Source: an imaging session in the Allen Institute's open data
# Seven cells for eight pictures: a familiar world in the upper layers of visual cortex

In this patch of mouse primary visual cortex, a well-known photograph strongly drives only a handful of the imaged neurons. Of 130 excitatory cells, about two give a clear response to a typical flash. Seven well-chosen cells identify which of eight pictures is on the screen nearly as well as the whole population does. The two strongest responders stay silent while their picture is visible and fire when it disappears.

The cells that respond to a picture's arrival also carry a memory of it, which outlasts ten or twenty seconds of a different picture. Yet a clear signal here does not ensure that the animal acts. The cortex represents two of the pictures as well as the rest, and the mouse largely ignores them.

## The circuit and the task

The cells lie 175 µm deep, in layer 2/3, in a field about 350 by 400 µm. Excitatory neurons in this layer combine input from layer 4 with local excitation and inhibition, and pass the result to higher visual areas. Here they expressed the calcium indicator GCaMP6f and were imaged 31 times a second at the Allen Institute. Response sizes are percentage changes in fluorescence. The neuropil, the mesh of axons and dendrites between the cell bodies, gives a second, pooled measure of local activity.

The mouse, a four-month-old female, was head-fixed on a running disc. She had seen the eight photographs, here called A to H, in twelve earlier sessions. One picture flashed repeatedly, 250 ms on and 500 ms grey, and a lick just after it changed earned water. Occasional flashes were omitted. Grey screen preceded and followed the hour-long task, and the session ended with ten showings of a 30-second film.

This mouse was restless. She ran for 92% of the task and reported 94 of 145 scored changes, but she also cut short 84% of trials by licking too soon. Each early lick postponed the change, so one picture could repeat for as long as 146 seconds. Her impatience thus exposed what the cells do under prolonged repetition.

## Each picture has its own few cells

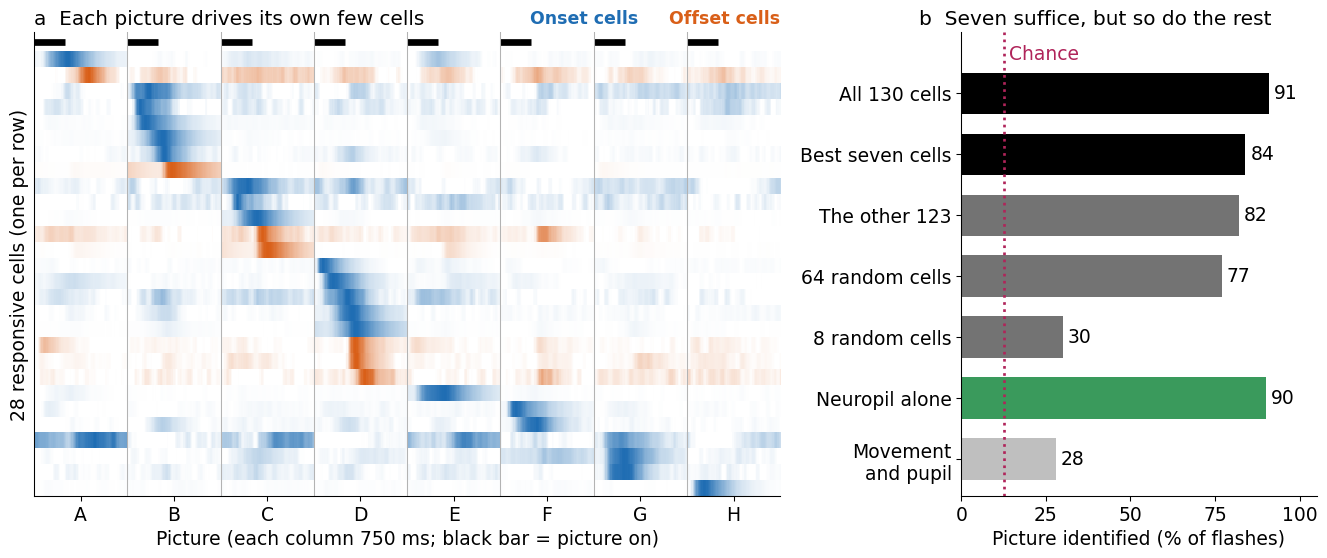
Twenty-eight cells (22%) responded consistently to at least one picture with an average rise of 3% or more. No cell did so when the timing was scrambled. The count depends on the threshold: 12 cells exceeded 10%, and 81 exceeded 1%, a level at which stray neuropil light matters. Each picture drove between one and eight cells. Of the 28, 22 responded to a single picture, and the typical cell's second-best response was only 13% of its best. In panel a, where each row is scaled to its own peak, the groups barely overlap.

So few cells suffice because the best ones are dependable (panel b). On flashes held out for testing, the full population identified the picture 91% of the time, against 12.5% by chance. The best seven cells reached 84%. Each preferred a different picture, leaving the eighth to be recognised by their silence. Eight cells drawn at random reached only 30%, and even 64 reached only 77%. Running, pupil size, eye position and brain motion together gave 28%, but allowing for them cost the cells only about one percentage point, so movement does not explain the code.

The seven are not the only carriers, however. The other 123 cells together reached 82%, perhaps helped by stray light, and the neuropil alone reached about 90%. Strong responses are rare among these cell bodies, but information about the picture is spread through the tissue around them.

Such sparseness is known. Yoshida and Ohki (2020) found that a natural image drove about 1.5% of cells above a 10% threshold in awake mice, and the corresponding figure here is about 1.3%. The probable cause is that a cell crosses threshold only when the picture closely fits its receptive field, while inhibition holds down partial matches. Imaging exaggerates the effect, because it misses most isolated spikes (Huang and colleagues, 2021). A silent cell here is one that is not firing bursts.

## The strongest cells report a picture's disappearance

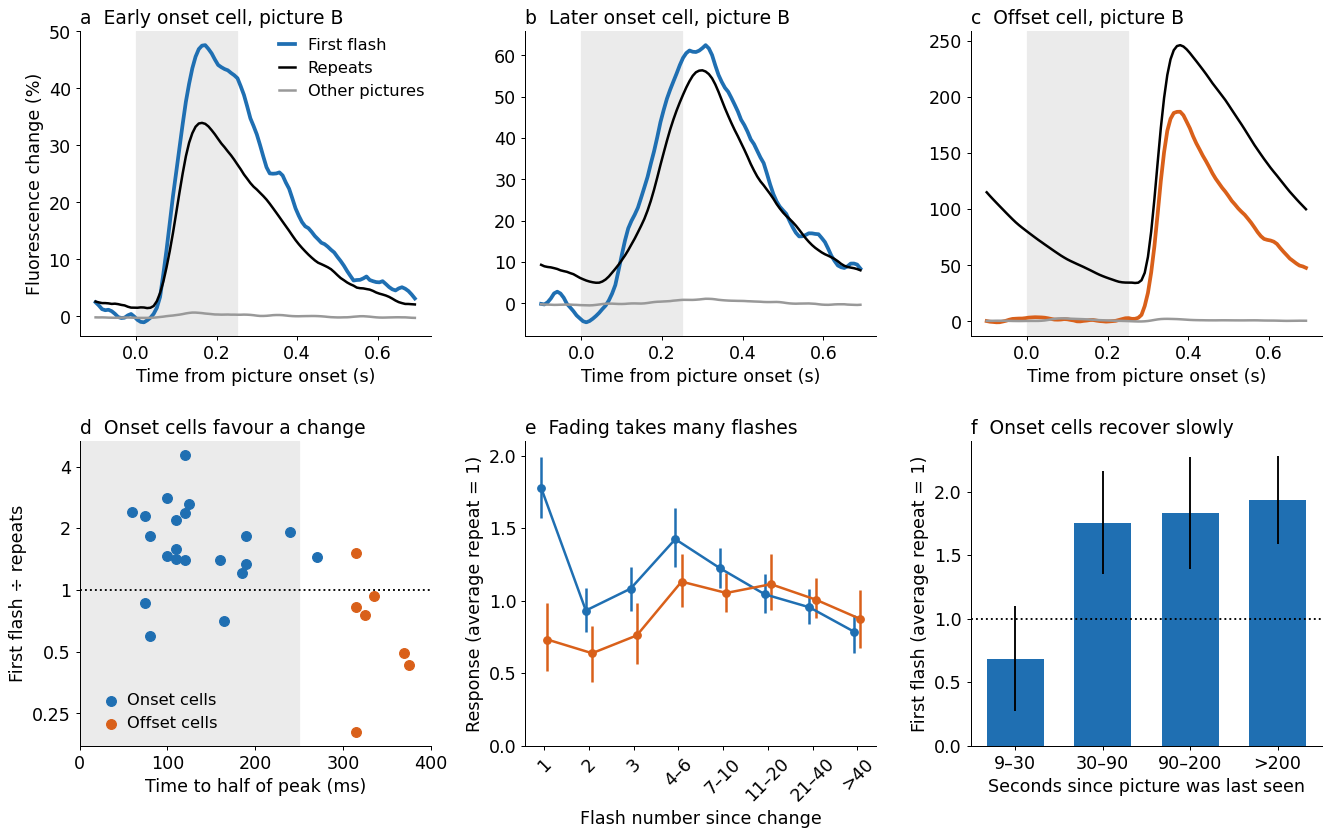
Twenty-one of the responsive cells were onset cells, which began firing while their picture was visible. The other seven were offset cells, which waited until the screen returned to grey. Panels a to c show three cells that share picture B and fire one after another. Picture D had the widest spread: its eight cells reached half their peak between 60 and 370 ms after it appeared. Absolute times are uncertain by about 30 ms.

The two largest picture responses in the field belonged to offset cells, with average peaks near 250% and 100%. The larger responded on every one of 371 repeats of picture B, about equally with and without licking. Its response to the end of any other picture was at most 3% of that size. The second responded on 95% of repeats of picture C. The other five offset cells were much weaker and less reliable.

These cells do not simply keep time with the flashes. When an expected flash was omitted, the offset response vanished too. Indeed, no cell in the field raised its average activity by as much as 2% during omissions.

Offset cells reached half their peak 65 to 125 ms after the picture vanished, and the quickest onset cells needed 60 to 80 ms after it appeared. This similarity suggests that both are driven directly by a change in light. A cell that prefers the photographic negative of a local patch would be held down by the picture and then excited by the return to grey, perhaps helped by rebound from inhibition. In keeping with this, two offset cells gave small, ordinary onset responses to other pictures. The mechanism remains an inference, and because every flash lasted equally long, a fixed long delay cannot be strictly excluded.

## Onset cells remember a picture for tens of seconds

Onset cells favoured a change (panel d). Eighteen of the 21 responded more to the first flash of their picture than to repeats, meaning the fifth flash onward. The median ratio was 1.6. Only one of seven offset cells did so, and their median ratio was 0.76.

Behaviour could account for much of this contrast. Offset cells fire just as the mouse brakes to lick, and on average their responses were lower when she did. On changes that she ran straight through, onset cells still gave about twice their repeat response, so their change signal does not need a lick. That figure, however, owes much to picture G, which has no offset cells. On the 19 such changes to pictures with both kinds of cell, onset cells gave about 1.2 to 1.5 times their repeat response and offset cells 1.0 to 1.2, a difference within chance. Whether the two kinds truly adapt differently remains open.

Onset responses went on fading for a long time (panel e; error bars are 95% intervals). Taking the average repeat as 1, they started at 1.8, dipped while the mouse slowed to drink, and returned to 1.4 on the fourth to sixth flashes. Beyond the fortieth flash they were down to 0.8. They declined within 31 of 42 long runs of one picture. Responses also fell by about a third over the hour, perhaps partly because the tissue drifted. The fading with repetition remained in 19 of 21 cells after allowing for this and for running, pupil size and gaze.

Recovery was slow as well (panel f). One omitted flash brought the response only to 1.15. More surprisingly, when a picture returned after 9 to 30 seconds of other pictures, its first flash evoked only 0.7, compared with 1.8 after longer absences. The change signal had disappeared, although the change on the screen was just as real. This rests on 15 quick returns, but it is unlikely to be chance (p = 0.0003). It held when the mouse was running, and it also appeared in the neuropil. Nor did it reflect general fatigue after a recent change, because other pictures arriving equally soon evoked 1.7.

Hu and colleagues (2021) proposed that depressing synapses provide the memory needed for this task, and modelled them with a recovery time of 1.5 seconds. These cells show a much slower trace that is specific to the picture. Slow synaptic depression or a lasting potassium current could produce it, either in these cells or earlier in the visual pathway, and this recording cannot distinguish them. Whether the trace affects behaviour is also open. The mouse reported 7 of 14 scored quick returns and 66% of changes after longer absences, a difference within chance.

## Two pictures reach the cortex but rarely move the mouse

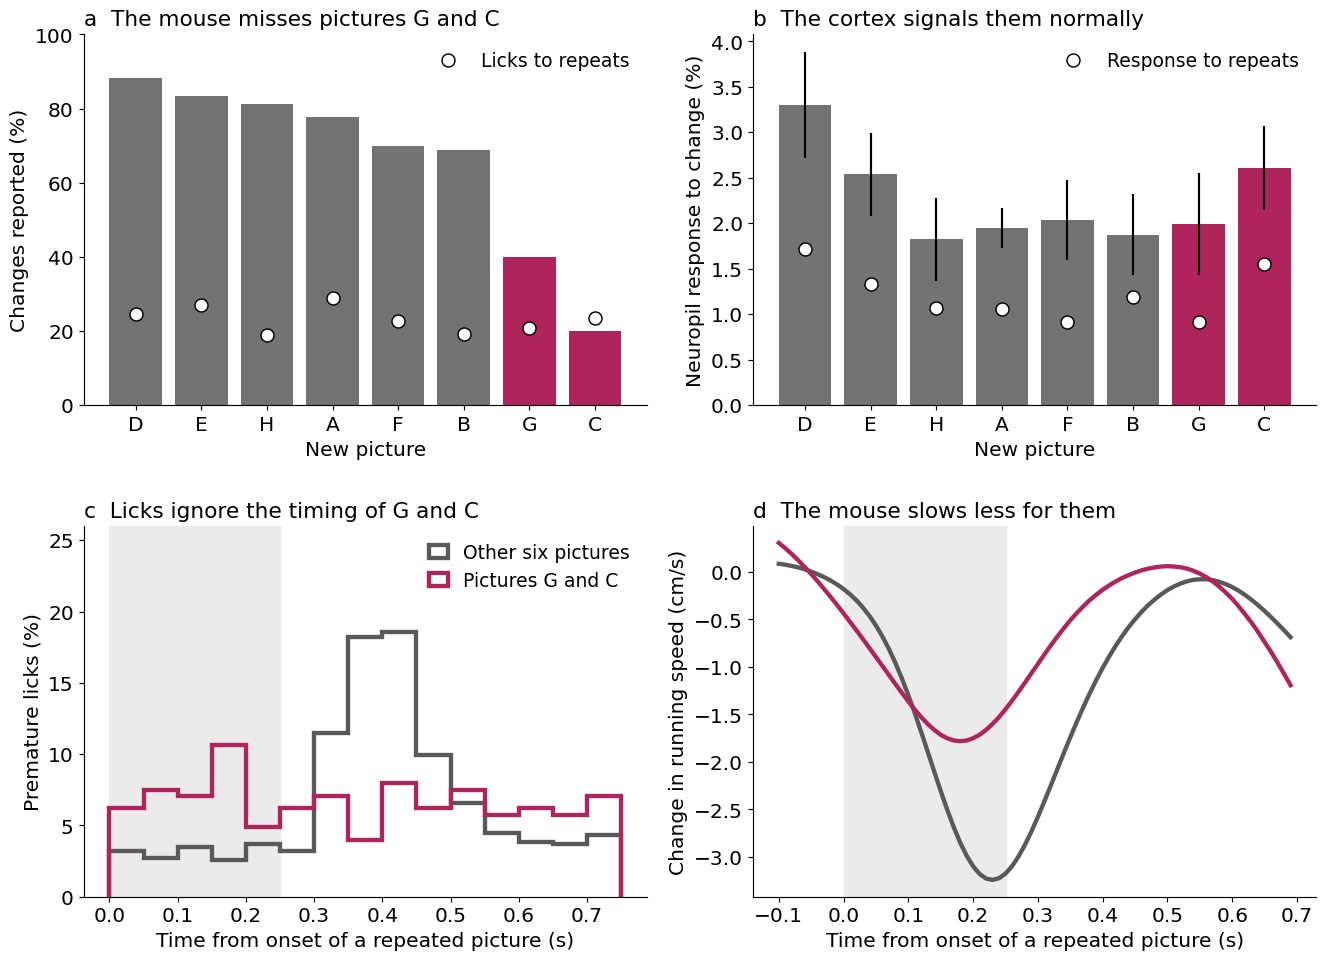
Success depended strongly on which picture arrived, and not detectably on which it replaced. The mouse reported 4 of 20 changes to C and 8 of 20 to G, against 82 of 105 changes to the other six. She licked after about a quarter of unchanged flashes anyway, so her performance on C was no better than guessing.

The cortex showed no matching weakness. Within 280 ms, before a typical lick, the cells identified the new picture on 35 of 40 changes to C or G, and on 93 of 105 other changes. The neuropil response averaged 2.3% for both groups. The cells preferring G had the largest change signal of any picture, 2.9 times their repeat response. Those preferring C had one of the smallest, 1.3, but the cells preferring B were no better, and the mouse reported 69% of changes to B.

Her behaviour between changes points to the same two pictures. During the six easy pictures, premature licks were timed to the flashes, with 58% of bouts starting 300 to 500 ms after onset. During C and G she licked about as often, but only 25% of bouts began in that window, as expected from random timing. Even when she did not lick, each easy flash briefly slowed her by 2.8 cm/s relative to her speed before and after. Flashes of C and G slowed her by 1.3 cm/s. Across the eight pictures, the depth of this hesitation tracked how often she reported the change (rank correlation 0.79, p = 0.02).

These two pictures thus have a weak hold on action, whether they are new or repeated. One guess is that the mouse relies on a coarse feature, such as a strong light transient in one part of the screen, which C and G lack. Cortex serving another part of the visual field, or the superior colliculus, might carry that feature. The session shows only that the information present in this patch is not enough to produce a lick.

## Running doubles the onset response

Late in the hour the mouse alternated between running and standing. Within those last 14 minutes, onset cells responded to repeats at 0.93 of their session average while she ran and at 0.47 while she stood. The effect resembled a switch: over the whole session, their responses were nearly flat from 20 cm/s to beyond 50 cm/s. The two strong offset cells also weakened when she stood, one by about half and the other by four-fifths, although this rests on only 18 and 9 flashes. The five weak ones were too erratic to judge.

This change of state creates what looks like a decision signal. Onset cells responded more on reported changes than on missed ones, 2.0 against 1.4. But a standing mouse reported only 4 of 24 changes, and a running mouse reported 90 of 121. With the standing trials set aside, the responses were 1.96 and 1.95. Compared picture for picture, reported changes kept a lead of about 0.3, which is within chance. Onset cells also showed no extra response before mistaken licks. They follow the state in which the mouse is willing to work, with no clear link to her individual choices.

Locomotion is known to raise visual responses, with changes in the activity of several classes of inhibitory neuron (Pakan and colleagues, 2016). Neuromodulatory input, acting on those neurons and on the excitatory cells themselves, is a likely cause here. Running, arousal and motivation changed together, so their separate contributions are unknown.

## The quiet majority responds to other scenes

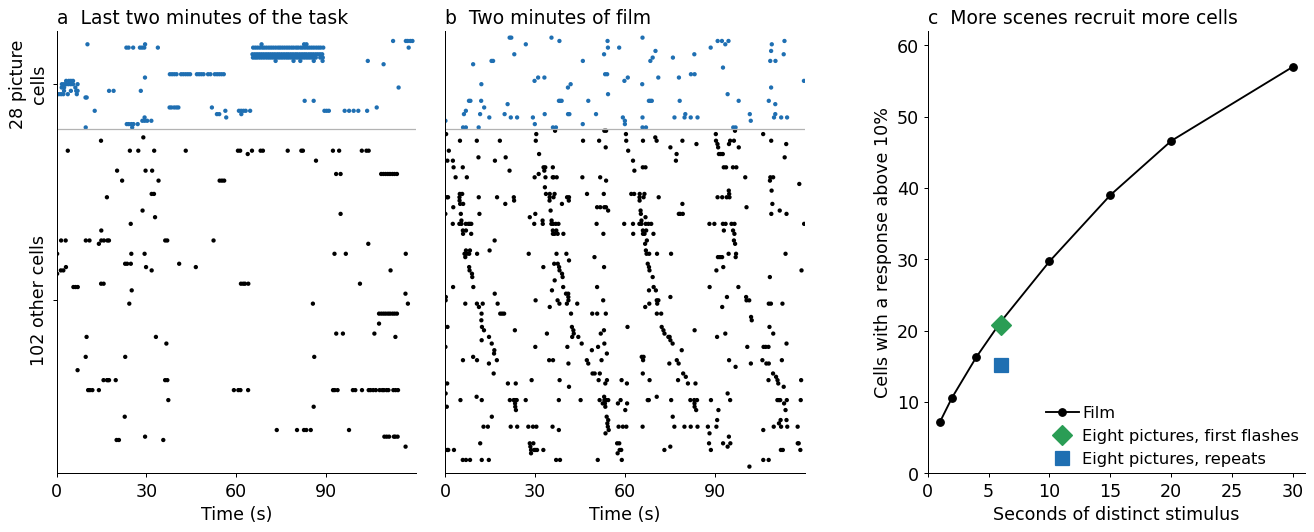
The other 102 cells produced about 0.7 calcium transients per minute during the task, much as they did while the screen stayed grey (0.5 to 0.7). During the film their rate rose to 2.5 per minute, and 64 of them fired at reproducible moments. The diagonal streaks in panel b are these cells, ordered by their preferred moment, firing in sequence on four showings. The increase remained when running or pupil size was matched. A cell's best picture response did not predict its best film response (rank correlation 0.03).

It is tempting to conclude that training has silenced the circuit's response to the pictures. Garrett and colleagues (2020) did find that familiar images recruit fewer excitatory cells than novel ones. The film, however, also contains many more scenes. Judged in the same way on ten presentations, the whole film drove 57 cells above 10%, but an average six-second excerpt drove only 21. One flash cycle of each of the eight pictures also totals six seconds. First flashes drove 21 cells, and repeats drove 15 (panel c).

Narrow tuning and a small stimulus set can therefore explain most of the silence, with recent repetition adding some more. Matching a moving film to still pictures is necessarily rough, and no novel pictures were shown, so an effect of familiarity remains possible.

## Cells that share a picture act mostly alone

Cells preferring the same picture were scattered. They lay 167 µm apart on average, compared with 162 µm for cells preferring different pictures.

They also shared little of their flash-to-flash variation. Among 27 pairs of onset cells with the same preference, the mean correlation was 0.11. It fell to 0.05 after allowing for behaviour, repetition and slow drift, although a few pairs stayed clearly coupled. Across all 130 cells the mean was 0.016, and the strongest shared pattern held only 3.5% of the variance. Neighbours within 25 µm were slightly more alike (0.037) than cells over 200 µm apart (0.015), a difference that light spilling between neighbours could explain. Measurement noise pulls all these values down.

The cells for one picture therefore do not appear to ignite together as a tightly connected assembly. Their different delays and largely independent fluctuations fit better with separate detectors, each matched to some feature of the same photograph and sharing a common dependence on the animal's state.

## How far this reaches

These results come from one plane in one mouse on one day. The sparse responses, the two strong offset cells and the mismatch between cortex and behaviour are well supported within the session. The weaker change signal of offset cells rests on seven cells and is entangled with braking, and the slow recovery rests on 15 events. Slow recovery makes the clearest prediction for other animals: if mice use this adaptation to detect change, they should more often miss a picture that comes back within half a minute.

